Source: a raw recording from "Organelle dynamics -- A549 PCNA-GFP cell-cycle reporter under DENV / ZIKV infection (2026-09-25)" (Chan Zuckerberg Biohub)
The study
Live A549 human lung adenocarcinoma cells, endogenously tagged with PCNA-GFP, were left uninfected or infected with Dengue or Zika virus (MOI 5; 70,000 cells seeded per well) and imaged in 3D on the mantis correlative label-free and light-sheet microscope. There are 33 fields per condition. Fields of one well can overlap, so they are not independent replicates.

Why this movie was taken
It is one of the uninfected control fields, for comparison with the infected wells; it was not chosen for what it shows and may be uneventful. Left panel: PCNA-GFP fluorescence (white), a cell-cycle reporter that marks DNA replication foci in S phase. Right panel: label-free phase of the same field, one plane. 91 frames, 30 min apart, from 3 h to 48 h after the other wells were infected; no virus was added here. 0.227 µm per pixel. Fluorescence is a projection that may not span the whole cell depth, shown at gamma 0.55 with fixed contrast; the brightest parts can saturate. Bleaching, drift and focus are uncorrected. The archive's virtual-stain and tracking data are not shown.

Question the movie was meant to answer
How do PCNA signal, cell-cycle state and cell appearance behave over about two days without infection?

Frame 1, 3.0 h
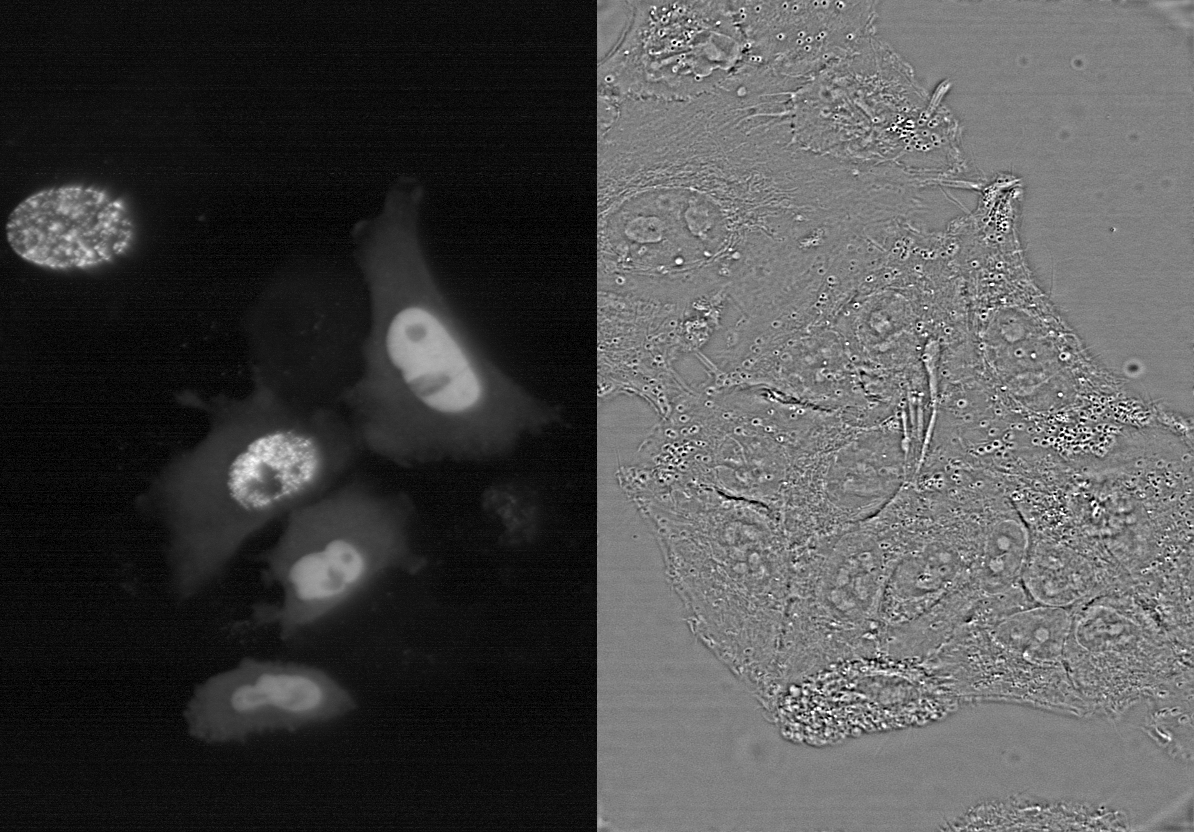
These A549 cells, epithelial cells from a lung adenocarcinoma, carry GFP on PCNA, the ring-shaped clamp that holds DNA polymerases on the template. In G1 and G2 PCNA is mostly free in the nucleoplasm and kept out of nucleoli. In S phase it loads at replication sites and appears as foci, typically many and fine early, fewer and coarser late. With no virus added, the movie tests how this cycle and cell appearance run unperturbed for two days.

The cells now form a spread, adherent island with open substrate beside it, and they are out of step with one another. Two nuclei are replicating DNA: a central one packed with fine foci around dark nucleoli, which suggests early to mid S, and a large one at the upper left with coarser clumps and almost no cytoplasmic signal. Three others hold smooth nuclear PCNA with dark nucleoli, so they are in G1 or G2, which one frame cannot separate. The lowest of these belongs to a compact, granule-rich cell at the island's edge, possibly stressed or less spread.

Phase shows many more nuclei with little or no PCNA-GFP. These cells may lack the tag, express little PCNA because they are quiescent, or lie outside the projected depth, so the reporter covers only part of the population.

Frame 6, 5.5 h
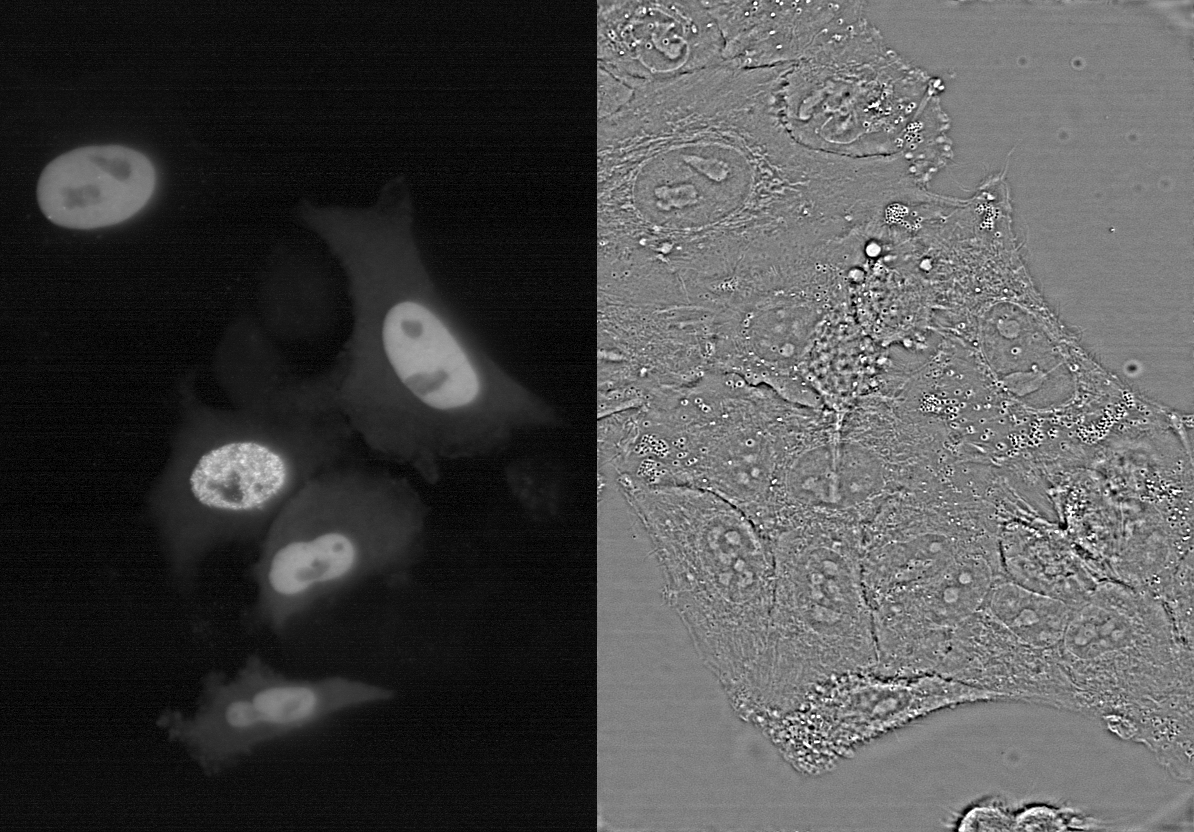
The large upper nucleus finishes replicating its DNA and enters G2. Its PCNA foci become coarser and sharper by 3.5 h, shrink to sparse points at the nuclear rim and around the nucleoli by 4.0 h, then give way to an almost smooth nucleoplasmic pool. Such sites typically hold late-replicating heterochromatin. As the last forks finish, clamps are probably unloaded and PCNA diffuses freely, leaving the nucleoli dark. The central nucleus keeps its dense, fine foci throughout, so it remains in S phase.

Two cells with little or no reporter appear to divide. The one above the central nucleus retracts, leaving fibres on the substrate, is round at 5.0 h, and by 5.5 h is two faint bodies respreading with a bubbly surface. Another, below the island, rounds at 5.0 h and is paired at 5.5 h. Chromosomes are not resolved.

The granule-rich edge cell stretches and flattens, which weakens my suggestion of stress.

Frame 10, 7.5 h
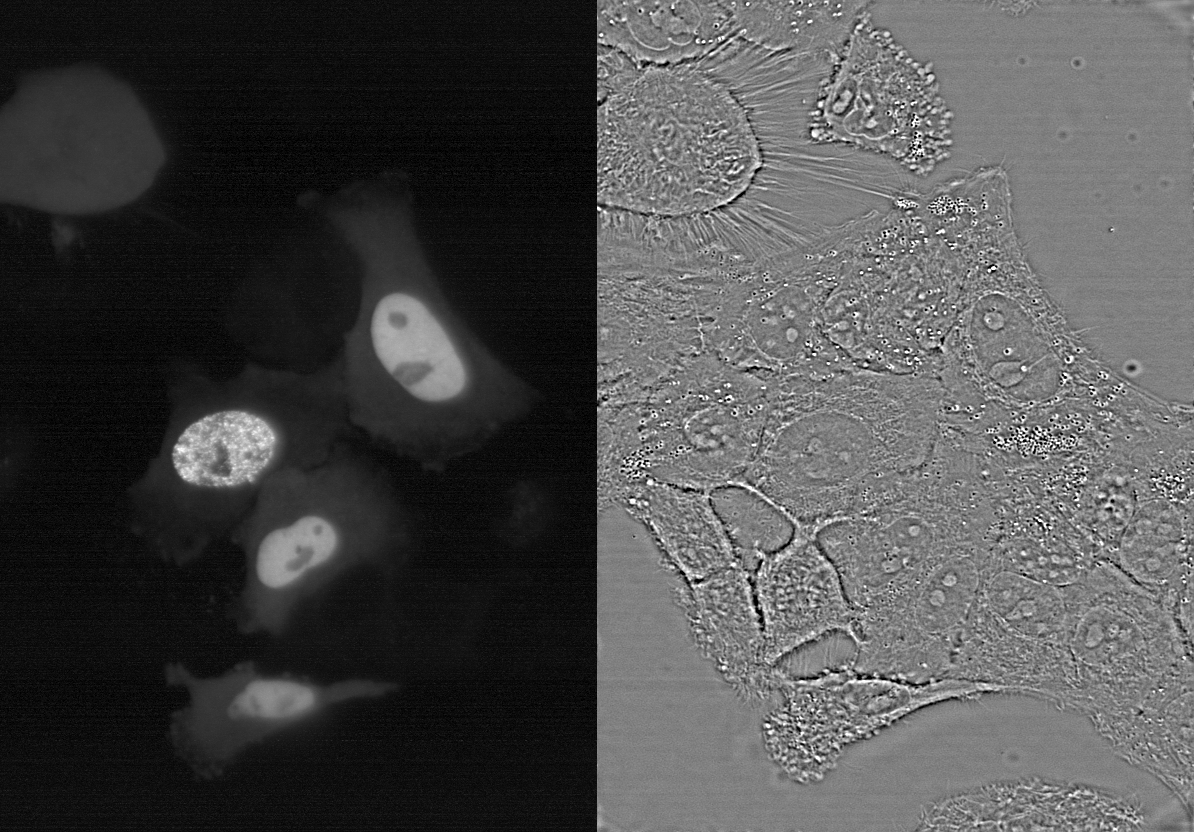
The large upper cell goes from G2 into mitosis. Its PCNA stays smooth and nuclear, with dark nucleoli, through 7.0 h; by 7.5 h it fills the whole rounded cell evenly and more dimly, with no nuclear border. The nuclear envelope has most likely broken down, diluting the free clamp into the cytoplasm rather than destroying it. Retraction fibres stay anchored to the substrate, marking its former spread area and probably guiding its respreading. Its foci had nearly gone by 5.5 h, so G2 lasted roughly 2 to 3 h, which confirms the earlier call.

A cell without visible reporter at the island's left edge loses its nucleoli at 6.5 h, rounds at 7.0 h and appears as two adjoining bodies at 7.5 h, probably daughters. Its neighbour has contracted, opening gaps; it may be entering mitosis too, or responding to lost contact.

The central nucleus enlarges slightly and keeps dense foci, so replication has now lasted at least 4.5 h. The other reporter-positive nuclei remain smooth.

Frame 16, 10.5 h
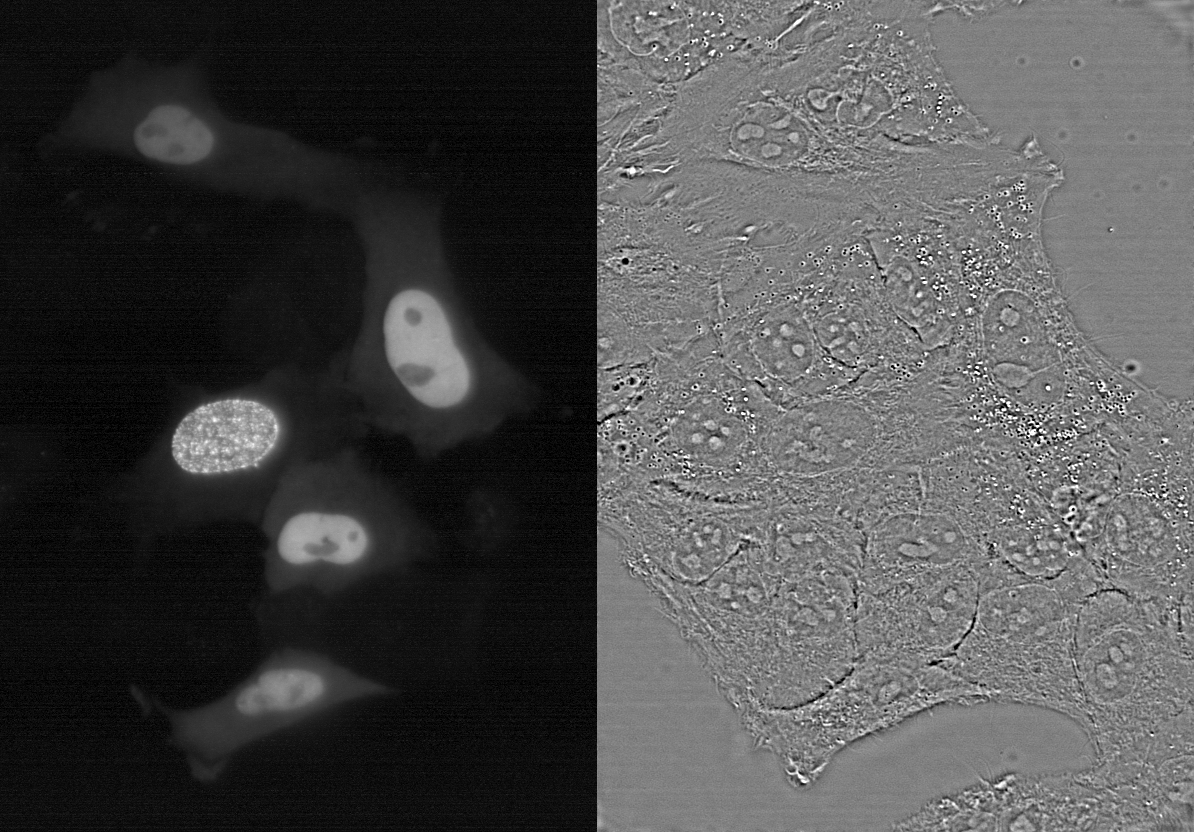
The large upper cell completes mitosis and at least one daughter enters G1. At 8.0 h its body is smaller and heavily blebbed beside a second PCNA-bearing body cut off by the field edge, probably its sister; such blebbing is typical of cortical contractility around cytokinesis. By 8.5 h the visible daughter is flattening and PCNA is concentrating in a small nucleus, so nuclear import has resumed across a rebuilt envelope. The nucleus then grows, regains dark nucleoli and shows no foci, while the cell spreads toward its neighbour. Envelope loss to import took about 1 to 1.5 h.

The central nucleus is still replicating after at least 7.5 h. Its foci become more distinct and line the rim, while the dark nucleolar area breaks up, suggesting a shift toward mid S with peripheral and perinucleolar chromatin engaged.

At the island's left edge, the contracted neighbour proves to be dividing too, although it never fully rounds: a cleft splits it into two bodies at 8.0 h, and by 8.5 h two nuclei with nucleoli lie where there had been one. With its neighbour's two daughters, it now makes a cluster of four young cells, which respread and seal the gaps by about 9 h.

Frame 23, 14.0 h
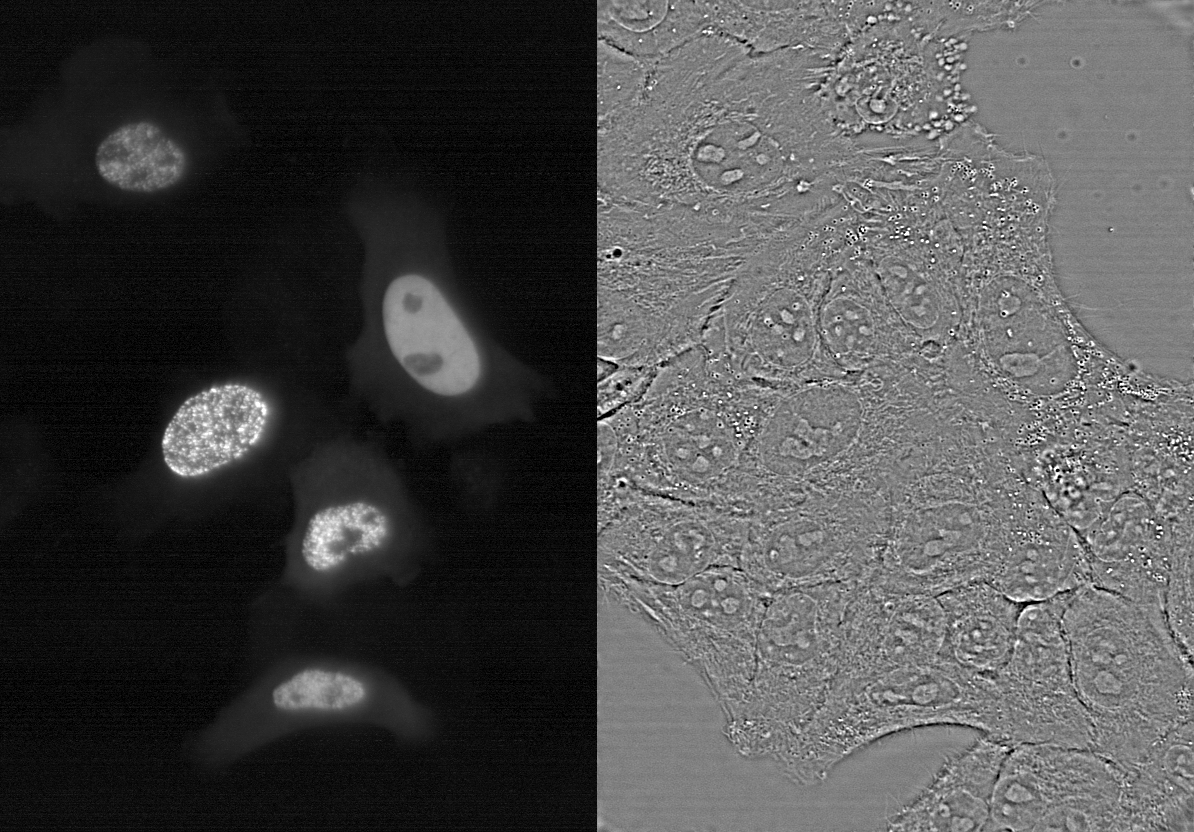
Three reporter-positive cells enter S phase, which places their earlier smooth PCNA pools in G1 rather than G2. The lowest edge cell is first: patchy foci appear at 11.0 h and become finer and more even by 14.0 h. In the cell below the central nucleus, PCNA is smooth at 12.5 h but in dense foci around dark nucleoli by 13.0 h, as clamps load at newly fired origins. The recently born upper daughter shows faint granules at 13.0 h and clear foci by 13.5 h, about 5 h after division, so its G1 was short. It also withdraws the extension that reached its neighbour.

The central nucleus is still replicating after at least 11 h. Its foci grow brighter and more separate, including at the rim, consistent with mid S. The large right-hand nucleus stays smooth and cannot be assigned to G1 or G2.

Among cells without visible reporter, one at the right edge rounds at 11.5–12.0 h, probably in mitosis. One at the lower right contracts and loses its nucleoli at 12.5 h, and a cleft crosses it by 13.0 h, so it probably divides without fully rounding. Another by the upper open substrate contracts and blebs by 14.0 h; division and stress both remain possible.

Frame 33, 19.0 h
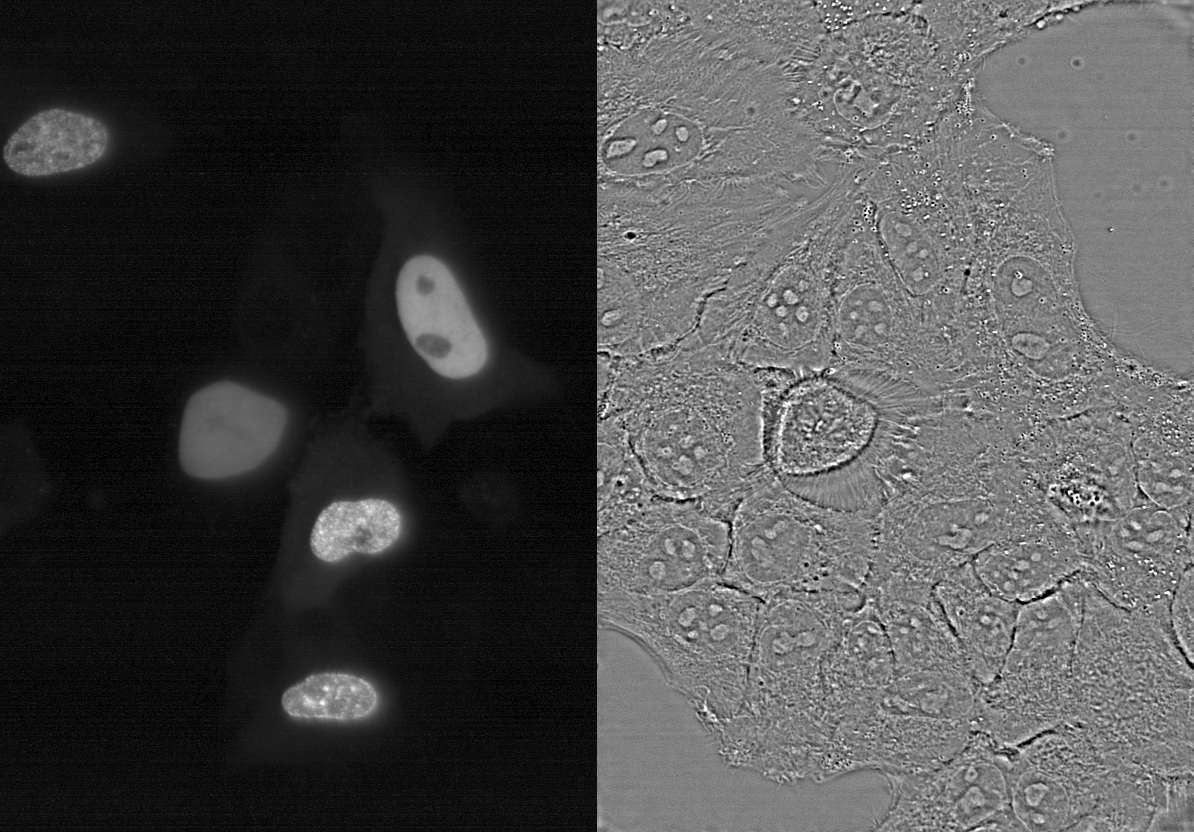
The central cell finishes S phase and goes through a short G2 into mitosis. Its PCNA gathers into fewer, larger foci by 16.5 h, with little left in the nucleoplasm, as the clamps concentrate at late-replicating chromatin. By 17.0 h nearly all have unloaded into a smooth pool around dark nucleoli, leaving only a few points at the rim. At 19.0 h PCNA fills a rounded cell tethered by retraction fibres, so the envelope has probably broken down. S phase lasted at least 14 h, and G2 about 1.5–2 h, close to the roughly 2 h measured from PCNA foci in HeLa cells [PMC3447815].

The other three S-phase nuclei keep replicating. The lowest now has bright, coarser foci at the rim and inside, so it is probably moving past early S.

The large right-hand nucleus has shown smooth PCNA for 16 h, too long for a G2 like these two; a long G1 or an arrest is likelier.

Among cells without visible reporter, two adjoining blebbed bodies at 16.5 h, probably new daughters, flatten by 17.5 h. The contracted upper cell respreads with no clear pair, favouring transient contraction.

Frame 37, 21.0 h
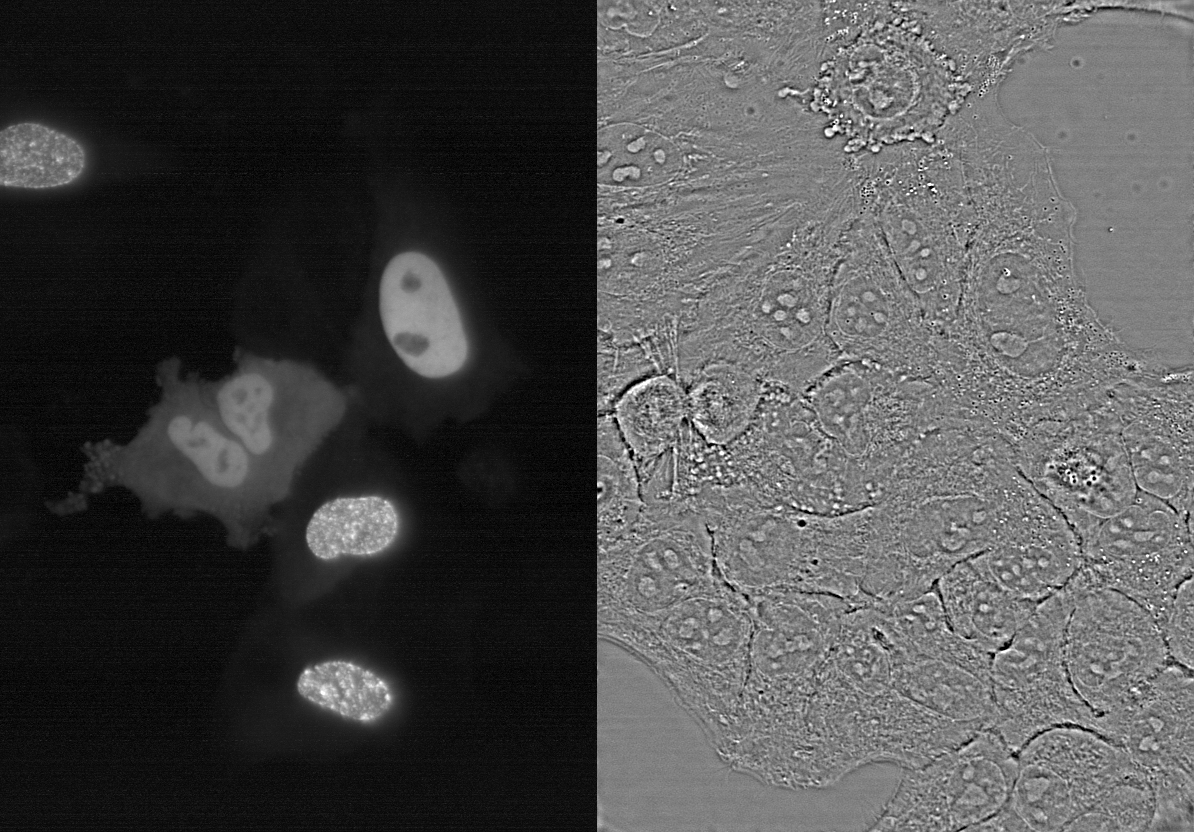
The central cell divides its chromosomes and builds two nuclei that reimport PCNA. By 19.5 h it is two blebbing bodies, each with a dim centre where condensed chromosomes probably exclude the clamp. By 20.0 h PCNA concentrates in two lobed nuclei, so import has restarted within about an hour of the rounded stage, as in the upper cell. Much PCNA is still cytoplasmic at 21.0 h, so import is incomplete. The nuclei move closer within one apparently continuous, spreading cytoplasm; a regressed furrow (binucleation) or two overlapping daughters would both fit.

The three S-phase nuclei continue replicating. Foci in the upper-left and middle ones become more distinct and line the rim, suggesting mid S, while the lowest keeps coarser, brighter clusters. The large right-hand nucleus stays smooth.

Cells without visible reporter divide too. One at the lower right loses its nucleoli at 19.0 h, shows separating chromosome bands at 19.5 h and has become two nucleolated cells by 21.0 h, without rounding up. A neighbour left of the central cell contracts at 20.5 h and is two rounded bodies by 21.0 h, probably a division. The upper cell contracts and blebs again but keeps its nucleus and nucleoli, so it has not entered mitosis by 21.0 h.

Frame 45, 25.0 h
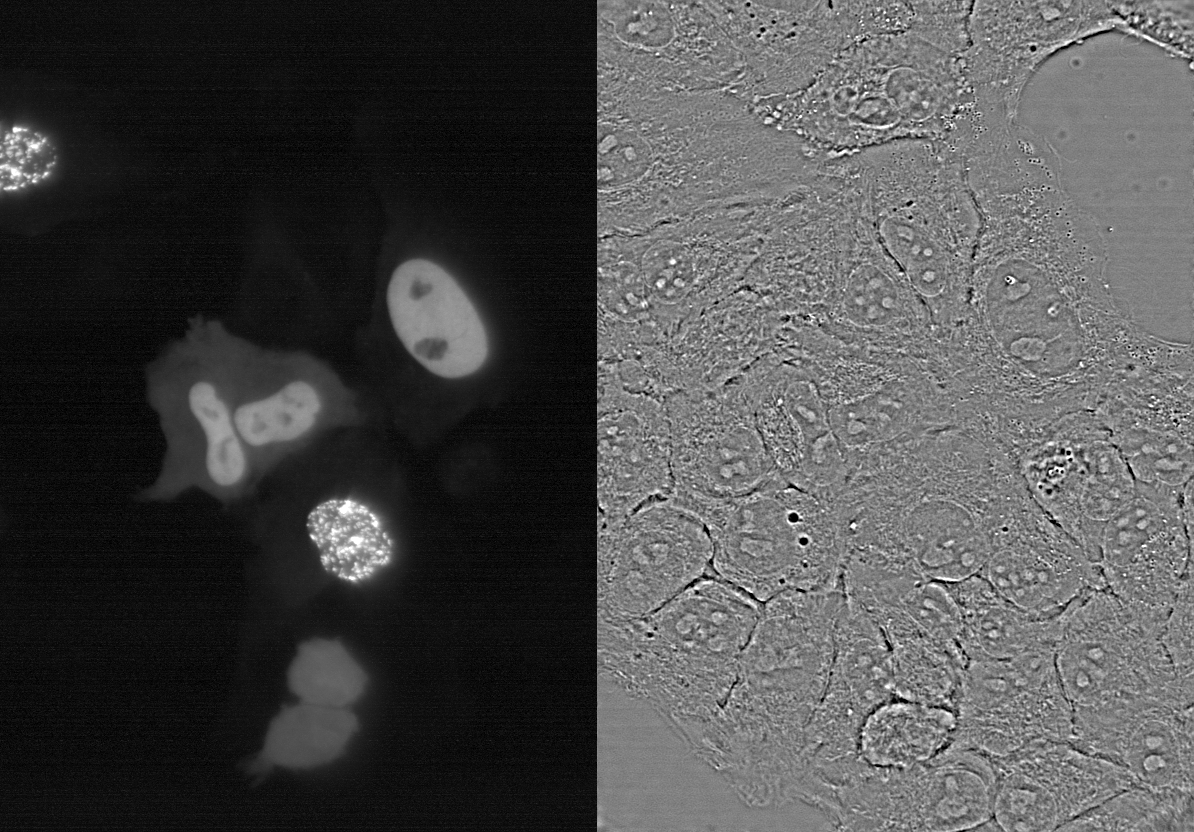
The lowest cell completes its cycle. Its PCNA foci dwindle to sparse late sites in a rising free pool by 22.5 h and are gone by 23.0 h, as the clamps unload. By 24.5 h the cell is round, with PCNA throughout except a narrow dark bar, probably a metaphase plate excluding it. By 25.0 h two adjoining PCNA-filled bodies indicate division. S phase lasted about 12 h and G2 about 1–1.5 h.

The middle and upper-left nuclei move toward late S, with PCNA concentrating in larger, brighter foci. The large right-hand nucleus stays smooth after 22 h, strengthening the case for long G1 or arrest.

The central pair shows no clear cytoplasmic border, which leaves binucleation and overlapping daughters equally open. Since 21.0 h its lobed nuclei have brightened by about a third while the cytoplasm has dimmed, so PCNA import is slow but still running.

The contracted upper cell, which has little or no reporter, rounds by 22.5 h, becomes two blebbing bodies at 23.0 h and respreads as two nuclei, so it divides. Toward the left, a neighbour loses its nucleoli by 24.0 h and contracts at 24.5 h, so it is probably in mitosis too.

